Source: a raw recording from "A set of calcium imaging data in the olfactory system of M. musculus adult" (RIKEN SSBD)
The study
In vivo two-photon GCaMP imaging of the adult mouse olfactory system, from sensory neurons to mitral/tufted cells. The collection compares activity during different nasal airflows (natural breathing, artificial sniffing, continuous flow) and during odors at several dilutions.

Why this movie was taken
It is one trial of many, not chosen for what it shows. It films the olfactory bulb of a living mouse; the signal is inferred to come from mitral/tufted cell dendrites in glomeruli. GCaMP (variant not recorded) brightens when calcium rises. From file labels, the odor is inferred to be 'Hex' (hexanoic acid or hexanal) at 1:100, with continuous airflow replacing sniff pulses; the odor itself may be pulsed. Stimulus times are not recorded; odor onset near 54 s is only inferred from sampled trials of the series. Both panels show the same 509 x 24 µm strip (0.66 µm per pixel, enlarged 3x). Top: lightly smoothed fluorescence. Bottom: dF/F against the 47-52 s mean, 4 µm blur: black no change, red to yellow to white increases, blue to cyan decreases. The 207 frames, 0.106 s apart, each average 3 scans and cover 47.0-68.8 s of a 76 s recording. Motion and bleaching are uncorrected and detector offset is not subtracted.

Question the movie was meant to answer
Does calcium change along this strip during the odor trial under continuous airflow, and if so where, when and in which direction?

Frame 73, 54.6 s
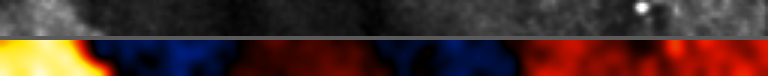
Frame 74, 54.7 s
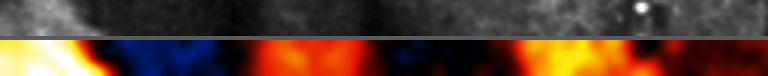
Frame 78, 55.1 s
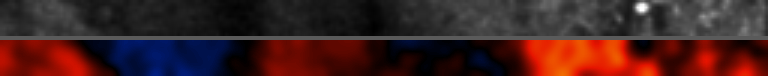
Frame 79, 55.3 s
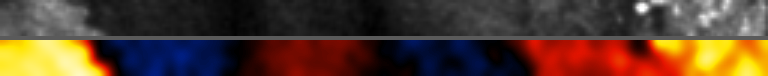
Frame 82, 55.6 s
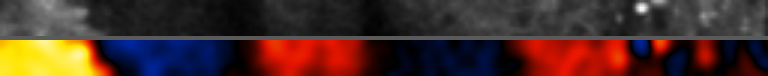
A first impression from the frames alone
Border cell appears to skip the first, strong burst and is recruited only from the second, then integrates. Seen: at 54.6-54.7 s the tufts of the end glomerulus roughly double their signal or more, but no compact body stands out at the border. At 55.0-55.1 s, when the tufts have drained, nothing is left glowing there. The border changes shape at 55.3-55.6 s and a distinct round body remains at 55.7 s. From then on it stays loaded through all later bursts and fades over seconds after odor. The earlier notes explain its persistence by slow somatic clearance, but a slowly clearing soma that had loaded in burst 1 should have been visible in the 55.0-55.1 s trough. Inference: the cell needs a second input (facilitating or polysynaptic drive, or a raised threshold), so it could be a juxtaglomerular neuron that reports sustained or repeated odor rather than onset. Its identity is unknown. Slow calcium rise in the soma is an alternative.

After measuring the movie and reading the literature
Glomerulus-border cell skips first odor burst, joins second
In one mouse's olfactory bulb, one small cell body at the edge of a responding glomerulus showed almost no calcium rise in the first odor-driven burst but lit up fast at the second, 0.6 s later, in 3 of 3 recordings; whether it needed a previous burst or simply a stronger one is untested.

What would decide the cause could not be run: no odor monitor, no other dilution, no paired-pulse trial, no cell label. The timing below is seen; its mechanism is not.

One compact body, about 10 µm wide, sits on the border of the leftmost glomerulus. In 3 of 3 trials it shows little or no calcium loading at the first odor burst and steps up at the second, 0.6 s later. Neuropil-subtracted steps are +1 then +250 (main), +9 then +239 (Hex_20) and -2 then +270 (Hex_19), with later steps shrinking to a plateau and a decay half-time of 1.6-2.2 s. With no subtraction at all, the signal left after burst 1 is 3-15% of that after burst 2 over 36 ROI choices per trial (medians 0.08, 0.10, 0.05), against tuft medians of 0.56-0.74. So 'skips' means 'at most a small fraction'. These are repeats of one cell in evidently one field, not a population.

Could the processing make this? Each frame averages three scans and the display is smoothed and gamma-coded. Averaging limits timing to about 0.1 s and smoothing bleeds tuft light into the body, which would add false burst-1 signal rather than remove it. No saturated pixels occur there in bursts 1-2 and no frames repeat. Movement is up to 0.4 px and a dim neighbour is alike in bursts 1 and 2, though it sits 1.1-2.3 SD below baseline in both. Two other spots, (641,33) and (619,17), load on burst 1 in all trials, so loading can be seen.

A slowly rising soma is unlikely: at burst 2 the body follows the tufts within a frame and it does not climb after burst 1, apart from +19 in the last frame in Hex_20.

The reader's inference that the cell needs a second input is only partly supported. Burst 1 is the weaker burst in the same tufts, 70-77% of burst 2, and glomeruli change between bursts as a still-rising odor might produce. Against a simple threshold, the body is already rising in 2 of 3 trials before the adjacent tuft passes its burst-1 peak; Hex_20 shows the opposite. I put weaker first drive at 0.48 and history dependence at 0.34.

The nearest opened paper, PMC8059884, shows facilitation over successive inhalations, including to hexanoic acid, but reports tufted somata closely matching their parent neuropil. PMC6397952 shows M/T cells silent on the first odor sniff that respond to a later increase. What is left is one border body out of step with its adjacent tufts. The source paper was not readable.

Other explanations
1. History-dependent recruitment (facilitation, polysynaptic drive, fading inhibition). For: onset-frame test in 2 of 3 trials. Against: Hex_20 does not support it; burst 1 weaker in 3 of 3; frames average 3 scans, so within-frame drive is unresolved. 0.34.

2. GCaMP non-linearity: some spikes at burst 1 undetected. Not excluded; 'silent' then becomes 'much weaker' (raw upper bound 3-15% of the burst-2 trough). 0.11 as main cause; compatible with the leading reading.

3. Slow somatic rise after loading at burst 1. Against: fast rise at burst 2 and no climb through the burst-1 trough, 3 of 3 (Hex_20 +19 in frame 78 is the only hint). 0.03.

4. Movement or focus. Against: shift up to 0.4 px, neighbour alike in both bursts, same burst in 3 trials. Slight neighbour dip from baseline remains unexplained. 0.02.

5. Processing or neuropil bleed-through. Bleed could create small apparent burst-1 signal, not a body lasting seconds after tufts fall; 0.02.

6. Pre-odor airflow rhythm as cause. 1.66 Hz before odor in Hex_20 and Hex_19, not in main; same result in all.

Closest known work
Nearest: PMC8059884 (passages opened; Moran et al. 2021). Same: successive inhalations give facilitating, adapting or suppressive glutamate and calcium signals in mitral/tufted glomeruli, including a facilitating rise to hexanoic acid; rising odor at the epithelium and entrained external tufted cells are named as causes. Differs: it reports tufted soma or dendrite signals closely matching parent neuropil. Left as new: a single border body nearly dark while the adjacent tufts respond, then recruited at the second burst.

PMC6397952 (passages opened): 7 of 28 positive concentration-change responses of M/T cells were absent on the first odorised sniff and appeared only after an upward step. Same: no first-sniff response. Differs: spikes, controlled steps, no soma-tuft comparison.

PMC3578271 (passages opened): juxtaglomerular ON, OFF and inhibited responses; odor not timed to respiration.

PMC6397951 (passages opened; abstract): onset latencies of juxtaglomerular cells narrowly confined within a glomerulus. Here one body is a cycle later than adjacent tufts; its parent glomerulus is not proven.

PMC6597857 (passages opened): single-inhalation dynamics by cell type. PMC5890244 (passages opened): diverse sister M/T responses, first-sniff analysis. PMC3610170 (one passage opened): sniff-by-sniff response amplitude used for prediction.

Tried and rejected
Slow somatic loading; focus or motion; pre-odor airflow as cause (see rivals). Diagonal process near (45,2): large at burst 1 (+395/+315/+308 against +532/+478/+549), inseparable from tuft, inconclusive. Instantaneous-threshold test at burst-2 onset: body leads in 2 of 3 trials, not in Hex_20, so it does not decide. Comparing tuft levels between trials: not used, baselines and ROIs differ. Second body at (660,1): skips burst 1 in 3 of 3 (+25/+25/+40 versus +416/+251/+305), but it is cut by the strip edge beside a bright spot and adjoins a glomerulus that itself responds weakly to burst 1, so it is not counted as a second case.

